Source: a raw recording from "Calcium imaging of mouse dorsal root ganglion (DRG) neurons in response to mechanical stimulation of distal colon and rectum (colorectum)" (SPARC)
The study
Colorectum, spinal nerves and DRGs were removed together and kept in 32–34°C Krebs solution. The authors applied mechanical stimuli (distension, mucosal shear), then acidic hypertonic solution or inflammatory soup, to the colorectum to characterise the chemosensitivity of its sensory neurons and map their positions in the ganglia.

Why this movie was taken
It is one of many recordings across ganglia, mice and stimuli, not chosen for what it shows. It shows the T13 DRG of a male mouse (14.5 weeks, saline group; the record does not explain the group). VGLUT2 neurons express GCaMP6f, brighter when calcium rises. The file name indicates mucosal shear, fluid flow along the colorectal lining (20–30 ml/min in the record); onset is not recorded. Top: widefield fluorescence, reduced in size. Bottom: same field, aligned, each spot's rise over its baseline relative to its surroundings (black none, white 4%), lightly smoothed in space and time. It hides field-wide changes; focus shifts, movement or debris can light it up, and rings or crescents during shifts are probably dust. 172 frames, listed as 0–39.9 s, keep one in 14 of 2400, so brief events can be missed. The record's frame rate does not fit this file; scale unknown.

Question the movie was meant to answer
Do any neurons in this ganglion change calcium during the mucosal shear recording, and if so where and when?

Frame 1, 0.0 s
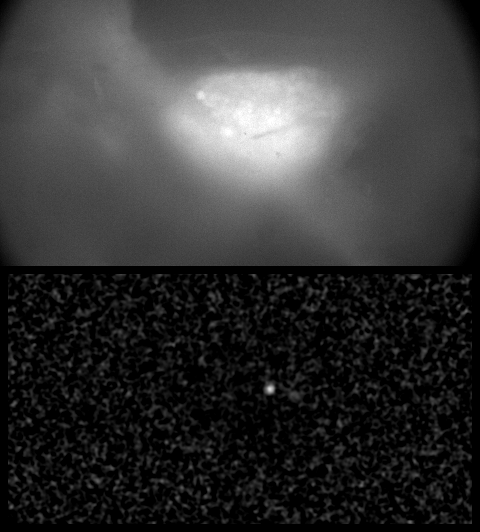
The T13 ganglion holds the cell bodies of sensory neurons, each with one axon that splits, sending one branch to the periphery and the other to the spinal cord. Only some of these neurons are likely to supply the colorectum, by way of spinal nerves left attached here. Fluid shearing the mucosa should deform the endings of suitable afferents, opening mechanically gated channels and triggering spikes. When spikes reach the soma, voltage-gated calcium channels open and GCaMP6f in the VGLUT2 neurons brightens; calcium is then buffered and pumped out more slowly than it enters. The experiment asks which somata show this.

The ganglion now glows as a compact body between dimmer nerve trunks, with a few distinct bright somata over out-of-focus haze. That resting brightness reflects indicator level, depth and baseline calcium, so it does not identify active cells. One compact, soma-like spot in the middle of the ganglion is already clearly above its own baseline, with a much fainter one beside it, while the rest stays at noise level. The first is probably a neuron with raised calcium. Because shear onset is unknown, it could be spontaneously active, already driven, or recovering from earlier firing; a local focus difference is also possible until its time course is seen.

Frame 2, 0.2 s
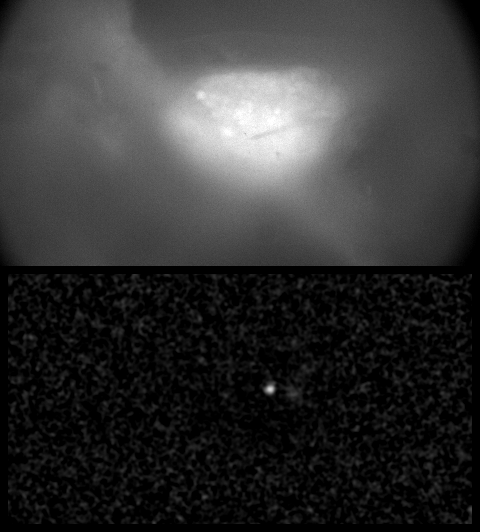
The system did not visibly change. The mid-ganglion neuron still holds its GCaMP6f signal above baseline, about as strongly as before and in the same soma-sized spot, and no other cell has clearly joined it. The faint patch beside it has become more diffuse but is still too close to the noise to count as a second responder.

A steady signal over 0.2 s fits either continued firing, with calcium entry balancing extrusion, or the slow tail of an earlier burst. In DRG somata calcium often takes seconds to clear, so this interval is too short to tell these apart, and the smoothing in time also favours persistence. The signal has not spread to neighbouring somata, as expected if each neuron is driven through its own axon, but this does not show that the drive comes from the colorectum. A fixed focus difference also remains possible.

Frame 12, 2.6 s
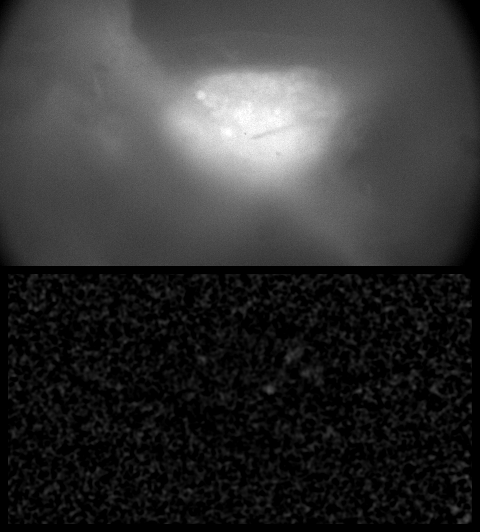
The mid-ganglion neuron is probably clearing calcium left from earlier firing. Its GCaMP6f signal fades steadily in place over about 2.4 s, from nearly 4% above baseline to somewhat under half of that, with no visible new rise. This weakens the idea of continued firing at a constant rate and makes a fixed focus difference unlikely. When spikes stop or become sparse, voltage-gated entry falls, and plasma membrane pumps, exchangers, ER uptake and mitochondria bring calcium down; GCaMP6f's own unbinding adds some lag. The listed times may not be exact, so this decay is only a rough guide to clearance.

The rise came before or at the start of the recording, so whether shear caused it cannot be told. The ganglion's texture and the dark streak near this neuron stay equally sharp as it dims, so a focus shift is a poor explanation for the fade. The faint, diffuse patches emerging nearby lack a clear soma shape and are not yet convincing responders.

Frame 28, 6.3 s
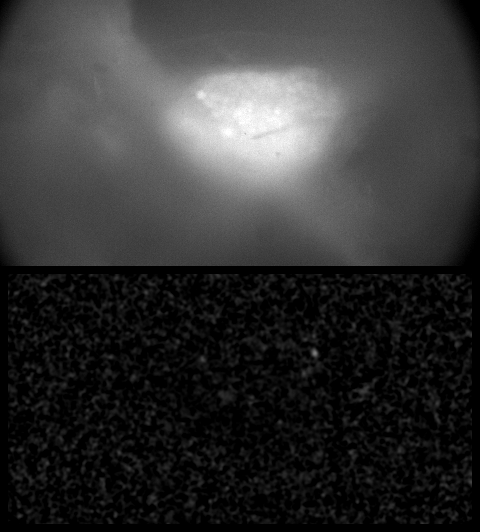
A second neuron may be starting to load calcium as the first finishes clearing. The mid-ganglion neuron's GCaMP6f signal sinks towards the noise by about 5 s without a clear rebound, so it probably fired few or no further spikes. The diffuse patches near it also fade, which supports leaving them out as responders.

Near the edge of the ganglion, away from the first neuron, a compact spot is just emerging at 5.6 s and stands out at 6.3 s. A local rise over about a second fits a few spikes reaching one soma and opening its voltage-gated calcium channels in succession. The spot is small and still weak, and faint streaks outside the ganglion appear with it, so slight tissue movement could contribute, although the ganglion itself hardly shifts. A slow decay in place would favour a neuron. Elsewhere within the ganglion another soma-sized spot shows very weakly around 5 s, at about 1%, and fades; it is too close to the noise to count. Even if both are neurons, two weak rises would not show that shear had begun.

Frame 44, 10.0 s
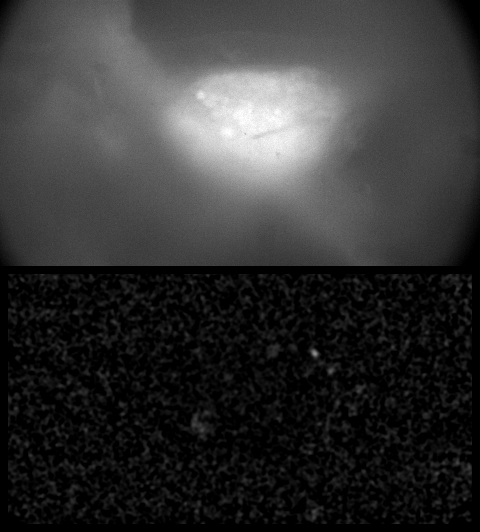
The second neuron, near the ganglion's edge, probably keeps receiving spikes in groups rather than clearing calcium from one burst. Its spot persists in place for 3.7 s: GCaMP6f dims slightly by 7.0–7.5 s, climbs to its strongest around 8.6–8.9 s, then loses about a third of that rise by 9.8–10.0 s. A renewed rise before full clearance fits intermittent firing, with each group of spikes adding calcium before pumps and exchangers remove the last load. The latest drop shows that clearance takes over quickly when the spikes thin out.

Faint patches just outside the ganglion also strengthen around 8.9–9.3 s, when the tissue makes a small shift, so movement may contribute, although the spot is already brighter at 8.2 s when they are weak. From about 9.3 s a broad, faint patch emerges near the opposite margin, and by 10.0 s a fainter soma-sized spot appears beside the second neuron. Both are new and weak, so they are not yet responders. The mid-ganglion neuron stays quiet, so there is still no coordinated recruitment that would point to shear onset.

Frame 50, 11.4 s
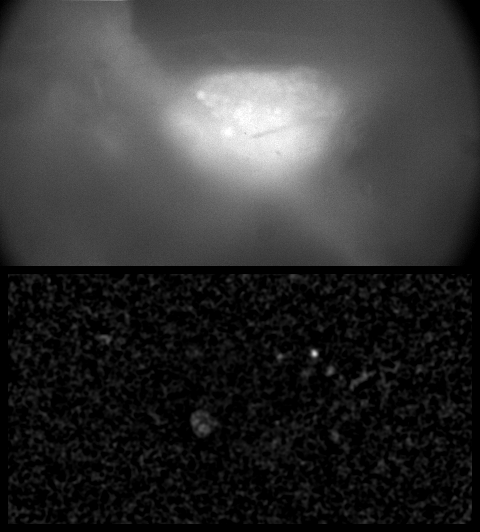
The second neuron, near the ganglion's edge, goes on receiving spikes, at times faster than it can clear calcium. Its GCaMP6f signal recovers from its dip at 10.0 s, reaches about 4% above baseline around 11.0 s, slightly past its earlier peak, then holds. After 5 s of partial dips and rises, this fits repeated groups of spikes, with entry through voltage-gated channels again outpacing pumps and exchangers.

The fainter spot beside it now recurs in the same place throughout, wavering without a clear trend, so it becomes a candidate third neuron. The two do not rise and fall in step, as expected if each is driven through its own axon. Deeper in the ganglion another soma-sized spot brightens weakly from about 11.2 s, in the place that flickered near 5 s; its recurrence makes it a possible further cell.

A broad disc also builds up near the opposite margin and shows a rim by 11.4 s. It is nearly three times as wide as the active somata, but it lies over the blurred part of the ganglion, where a deeper soma out of focus would spread into just such a disc. A drifting particle is the alternative. The tissue swings slightly around 11.2–11.4 s, which explains the streaks outside the ganglion and could colour the weaker signals. A few independent candidates do not yet establish a shear response.

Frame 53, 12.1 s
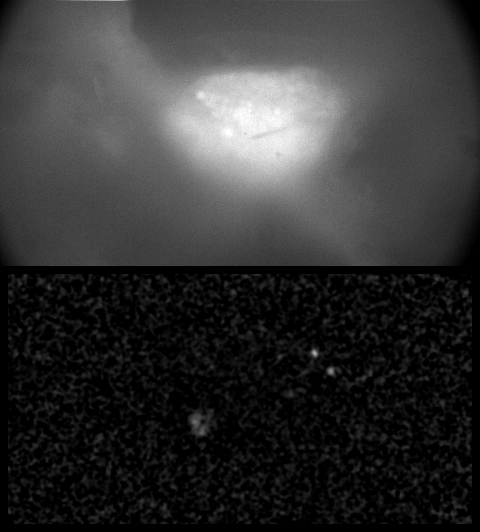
The second neuron begins to lose calcium while its candidate neighbour and a deeper cell each follow their own course. Over 0.7 s the second neuron's GCaMP6f signal eases from its plateau by about a quarter, as expected if its firing slows and pumps and exchangers outpace entry. Its neighbour, closer to the ganglion's edge, dips and then returns to a compact spot at the level it already reached around 11 s, so it is fluctuating rather than gaining calcium overall. The weak spot deeper in the ganglion peaks near 11.7 s and fades again by 12.1 s. These unlike time courses in nearby cells fit separate spike trains arriving along separate axons, and make the neighbour a stronger candidate.

The streak outside the ganglion and several faint patches fade by 12.1 s while both edge spots remain, so the spots do not simply follow that movement. The tissue does swing back over this interval by a small fraction of a soma's width, which could alter the weaker spots. The broad disc near the opposite margin persists through the swing, turning patchy and losing its rim. Several independently active cells still do not show that shear has begun.

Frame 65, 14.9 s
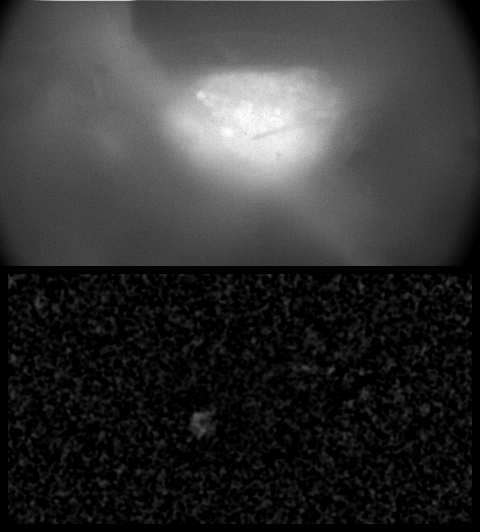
The active corner of the ganglion probably stops receiving strong spike input, and its neurons clear their calcium one at a time. The second neuron's GCaMP6f signal is strong until about 12.6 s, falls below half by 13.5 s and then trails off slowly, still just visible at 14.5 s, with no clear rebound. This tail of about two seconds resembles the first neuron's decay and fits pumps and exchangers outpacing entry once firing stopped.

The candidate third neuron fades to near noise by about 13.5 s, brightens again in the same place at 14.5 s and is already halved by 14.9 s. Its recurrence fits brief bursts, though such quick losses are unusual beside its neighbour's decay. Another compact spot, deeper in the ganglion, emerges from 12.6 s, holds from 13.1 to about 14.2 s and fades, making it a possible further responder with a short burst of its own.

A patch just outside the ganglion comes and goes over the same period, as the tissue shifts. The broad disc keeps its place and strength throughout, so it does not follow that movement; a deeper, defocused neuron holding raised calcium would behave this way, as might a stationary particle. Staggered, short-lived activity does not suggest a sustained shear response.

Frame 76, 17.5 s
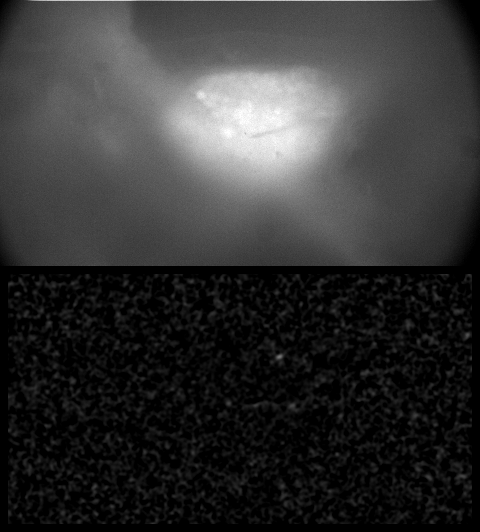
The ganglion becomes mostly quiet: the neurons near the edge do not resume their activity, and the mid-ganglion neuron stays at baseline, so their somata probably receive too few spikes to lift GCaMP6f above the noise.

The broad disc near the opposite margin holds until about 15.9 s, dims by 16.6 s and is gone by 17.0 s. It rose and fell once, in a fixed place, and it fades while the tissue keeps moving. That makes movement a poor explanation; a deep, blurred neuron clearing calcium is at least as likely as a particle leaving the focus.

The tissue now sways rapidly and rhythmically, by a small fraction of a soma's width, having started with the larger swings around 9–12 s. Pulsing fluid reaching the preparation could do this, so it may mark the flow, but nothing in the recording identifies its source.

At about 17 s a small spot appears within the ganglion, clear by 17.5 s, in the soma that flickered weakly near 5 s and 11.7 s. It is probably the start of stronger spike-driven calcium entry in that cell. A thin line lights up beside the dark streak, as slight movement would produce, so the spot needs to persist before it counts. No group of neurons has been recruited together.

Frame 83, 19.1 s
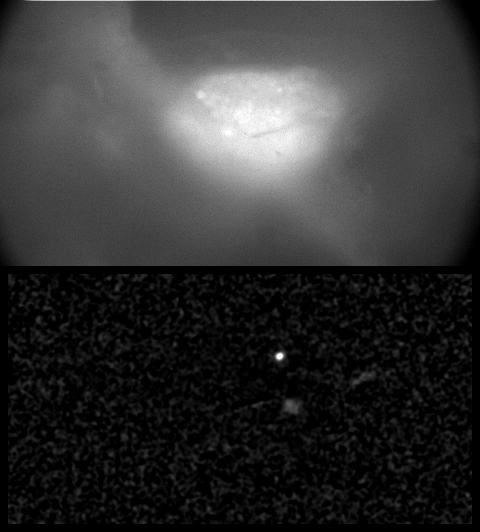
A neuron inside the ganglion is loading calcium strongly, the clearest response so far. The small spot of 17.5 s persists and brightens at every step to about 18.7 s, then stays near the top of the display range, which could hide any further rise. Its soma now also stands out in the raw fluorescence, where it was indistinct before. A climb of about a second that stays confined to one soma fits a train of spikes, each adding calcium through voltage-gated channels before the last load is cleared. Focus or movement would hardly brighten one soma this much while its neighbours stay unchanged.

A wider, dimmer patch near the end of the dark streak builds up over the same period. It may be a deeper, blurred neuron, but lines beside the streak and near the ganglion's margin point to slight movement, so it remains uncertain. If it is a neuron, near-simultaneous onset could reflect shared drive such as shear, or coincidence.

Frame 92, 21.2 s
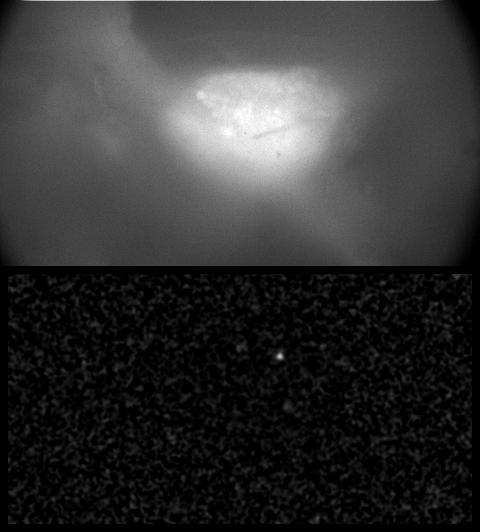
The strongly responding neuron has probably stopped firing, or slowed sharply, and is now clearing its calcium load. Its GCaMP6f signal stays near the top of the display range until about 20.1 s, then falls at each step to a little over half its peak rise by 21.2 s, and its soma no longer stands out in the raw fluorescence. A climb of about a second and a half, a short plateau and a smooth fall in the same soma fit one spike train. Once voltage-gated entry drops, pumps, exchangers and organelle uptake take over, and so far there is no rebound.

As it declines, a second soma several soma-widths away, near the ganglion's sharply outlined edge, brightens faintly from about 20.3 s. At just over 1% above baseline this could be a cell receiving its first few spikes, but it is weak.

The wider patch near the dark streak fades over the same period, with its own slower time course, while the line near the ganglion's margin flickers with the tissue's rhythmic sway. Because the patch rises and falls once instead of flickering, a deeper, blurred neuron is now the better reading, though not a certain one. Activity in one or two cells with a faint third fits brief drive or spontaneous firing better than sustained, widespread recruitment by shear.

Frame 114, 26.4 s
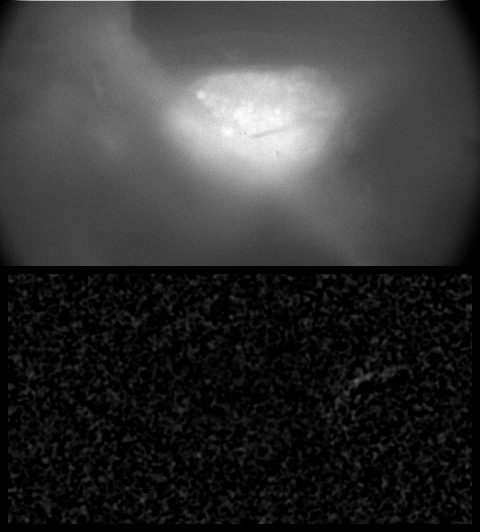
The strongly responding neuron finishes clearing its calcium, with a brief pause on the way. Its GCaMP6f signal drops to about a third of its peak by 21.9 s, recovers slightly around 22.2–22.4 s, then sinks to the noise by about 25 s. The small shoulder fits a few late spikes topping up calcium before pumps, exchangers and organelles removed the rest, and the whole tail stays in one soma.

The soma near the sharply outlined edge that brightened faintly at 20.3–21.5 s fades by 22.4 s and brightens again from 23.3 s, reaching nearly 2% above baseline at 23.8–24.3 s. It then dims slowly without quite returning to rest. Two rises in the same place, the second well clear of the noise, make it a probable neuron receiving small groups of spikes.

The wider patch near the dark streak lingers weakly and fades by about 26 s, as a deeper, blurred neuron clearing calcium would, although its outline is poor. A curved line beyond the ganglion's margin appears, fades and returns with the tissue's sway, so it is movement rather than axonal calcium. By 26.4 s no soma is strongly active, which argues against sustained shear-driven firing here.

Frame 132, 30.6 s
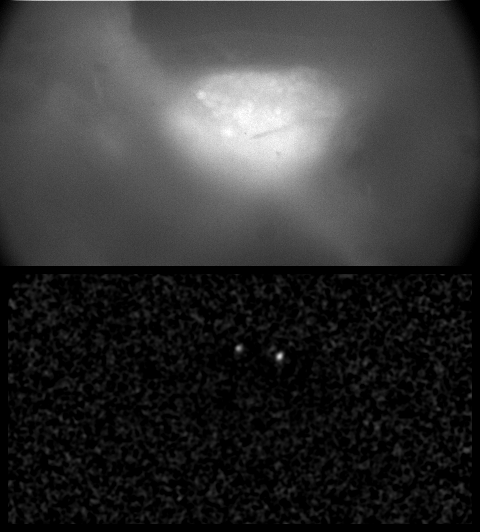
Two neurons probably receive spikes one after the other, and both have been active before. The first, near the ganglion's sharply outlined edge, is the soma that brightened weakly at about 21 s and 24 s. It stays slightly raised through 27–28 s, climbs steeply from 28.3 s to about 5% above baseline near 29.2 s, then falls in place to roughly half by 30.6 s. A rise of under a second followed by a smooth fall in one soma fits a stronger spike train on top of sparse earlier firing.

As it declines, the strongly responding neuron of 17–25 s starts a second bout. This soma, about six soma-widths away, begins to rise at 29.5 s and is compact and bright by 30.6 s. It had returned to baseline for several seconds, so this is fresh calcium entry, not a lingering load. A faint patch touching it peaks near 29.9 s and may be a neighbour.

The tissue's rapid sway dies down around 28 s, just before these rises, so that movement does not produce them. If the sway reflects flow, they could follow its end, but this is a guess from one coincidence. The offset of a second or more fits separate axons with different spike timing, either spontaneous or weakly driven.

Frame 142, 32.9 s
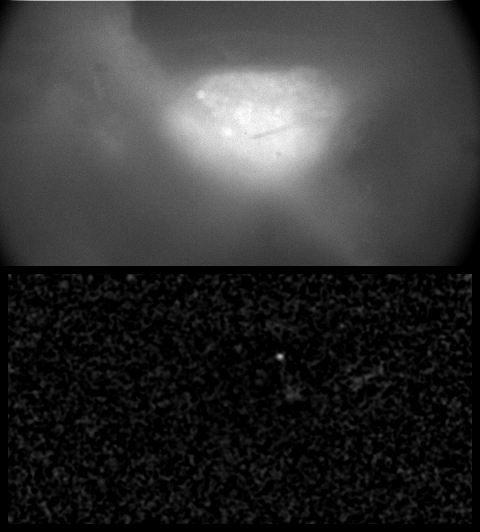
Both active neurons pass their peaks and clear calcium, the re-activated strong neuron trailing the edge neuron by about two seconds. The strong neuron's second bout reaches about 4% above baseline around 31.0 s and stays near that level, with a shallow dip, until about 32.2 s, so spikes probably kept arriving for a second or more. It then falls in place and is still distinct at 32.9 s. This bout is smaller than its first, as fewer or slower spikes would make it. The edge neuron falls slowly from its peak, pausing around 30.8–31.3 s, and nears the noise by about 33 s. The faint patch touching the strong neuron is lost by about 31.5 s, so it does not count as a responder.

From about 32.4 s a new wide patch begins to brighten right at the end of the dark streak. It lies about one patch-width from the patch of 17–25 s, so it is a different source and not a return of that one. It is faint so far, and slight movement of the streak or a deeper, blurred neuron could each explain it. Firing remains brief and sparse, with no sustained group response visible.

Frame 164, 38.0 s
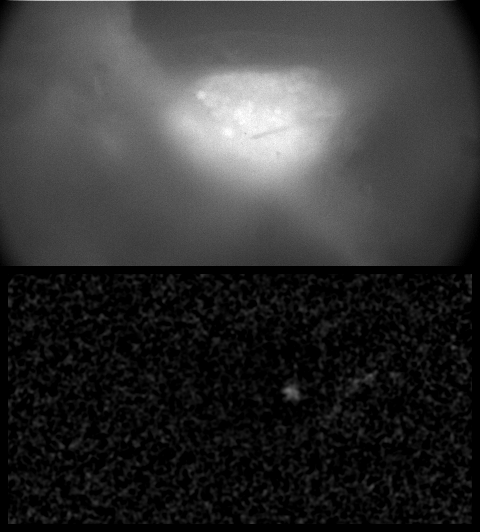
The strong neuron finishes clearing its second calcium load. Its GCaMP6f signal weakens at 33.8 s, is faint at 34.5 s and reaches the noise by about 36 s, some 4–5 s after its peak and with no rebound. This resembles its first recovery and fits pumps, exchangers and organelles removing the load once firing stopped.

The edge neuron does not settle fully. After nearing the noise at 33 s it is slightly raised again from 33.6 to about 35.5 s and once more near 37.5 s, at little over 1% above baseline. The place is the same each time, so sparse further spikes in that cell are likely, though each rise is weak.

The wide patch at the end of the dark streak builds slowly from about 32.4 s and becomes more compact, reaching about 2% above its surroundings by 37–38 s. It is round and much wider than the thin streak, nothing darkens beside it to balance it, and the rest of the streak stays in place. Slow calcium loading in a deeper, blurred neuron therefore fits better than the streak drawing back, although a local shift at its end cannot be ruled out. A few cells on separate schedules still give no sign of sustained shear-driven firing.

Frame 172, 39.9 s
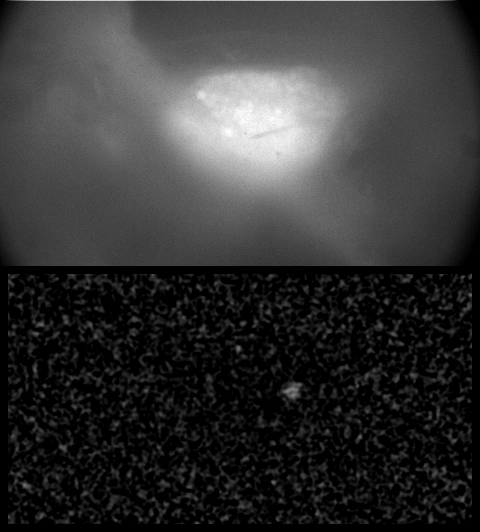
The edge neuron starts to load calcium again as the recording ends. Its spot strengthens from about 39.0 s to nearly 2% above baseline at 39.7–39.9 s, in the soma that peaked at 29.2 s and was weakly raised several times around that peak. This fits a cell firing in small, repeated groups of spikes. The recording stops before any decay could be seen, and noise is higher in the last frame.

The patch at the end of the dark streak keeps its place and is as strong as ever, while the line beyond the margin weakens and wavers. This separation favours slow calcium loading in a deeper neuron, but a fixed local shift at the streak's end would persist in the same way.

Overall, two neurons give the clearest evidence, each active more than once: the strong neuron at about 17–25 s and again at 29.5–36 s, and the edge neuron with weak rises from about 20 s and a peak at 29.2 s. Their staggered, repeated timing fits sparse firing, either spontaneous or weakly driven. Without a known onset, shear can be neither credited nor excluded.

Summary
In this ganglion, spikes arriving along each sensory axon open voltage-gated calcium channels in its soma, and GCaMP6f brightens. Pumps, exchangers and organelles then clear the calcium over seconds. Most somata stayed at baseline, and a few rose at separate times. A mid-ganglion neuron was already raised at 0 s and faded by about 5 s. A neuron near the edge waxed and waned from about 5.5 to 15 s, probably with intermittent firing, beside a less certain, flickering neighbour; another cell rose briefly at about 13–14 s. The strongest neuron flickered near 5 s and 11.7 s, rose from 17 s to 6–7% above baseline, cleared by about 25 s, then fired a second, smaller bout at 29.5–36 s. A neuron near the sharply outlined edge rose weakly at about 21 s and 24 s, peaked at 29.2 s, and was rising again at the end. A broad disc (9–17 s) and two separate wide patches by the dark streak (17–26 s, and from 32 s) are probably deeper, blurred neurons, though particles or local shifts are not excluded. Lines outside the ganglion are movement. Listed times may not be exact.

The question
Yes for activity, not settled for shear. The best evidence is the strong neuron inside the ganglion (17–25 s and 29.5–36 s) and the neuron near the sharply outlined edge (peak 29.2 s), because each rises and falls repeatedly within one soma. The edge neuron of 5.5–15 s is also convincing; the mid-ganglion neuron (0–5 s) shows only a decay. The movie does not show that shear caused any of this: its onset is unknown, responses are staggered, and no sustained group appears. The tissue sways rhythmically from about 9–12 s until 28 s, which could be flow, but one of two other shear recordings lacks such sway. Two neurons were active before it began. Brief events between kept frames and field-wide changes could be missed, so the quiet neurons are not proven unresponsive.

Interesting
1. The same two neurons are active more than once. The strong neuron's second bout follows the other's peak by about two seconds, whereas its first bout came before the other's first weak rise. The order is therefore not fixed, which weakens direct coupling through satellite glia and favours independent firing. Confidence in the identities is high, in the cause low. Repeated, timed shear, with and without gap-junction block, would test it.

2. In a distension recording of this same ganglion, the edge neuron, the brief cell of 13–14 s and the first wide patch brighten again in the same places, while the strong neuron and its partner stay silent. Recurrence supports their being cells. In similar lumbosacral preparations, afferents answering shear but not distension are classed as mucosal, and those answering both as muscular-mucosal (PMC6513768). These cells could fit those classes, but only if the stimuli drove them; confidence is low. Stimulus-timed repeats and retrograde labelling from the colorectum would decide.

3. The strong neuron was indistinct at rest, while the brightest resting soma, at the ganglion's margin, showed no clear transient. Resting brightness may therefore reflect indicator level or depth more than activity. Confidence is moderate, as bright cells may show smaller fractional rises. Nerve stimulation could test whether that cell can respond.

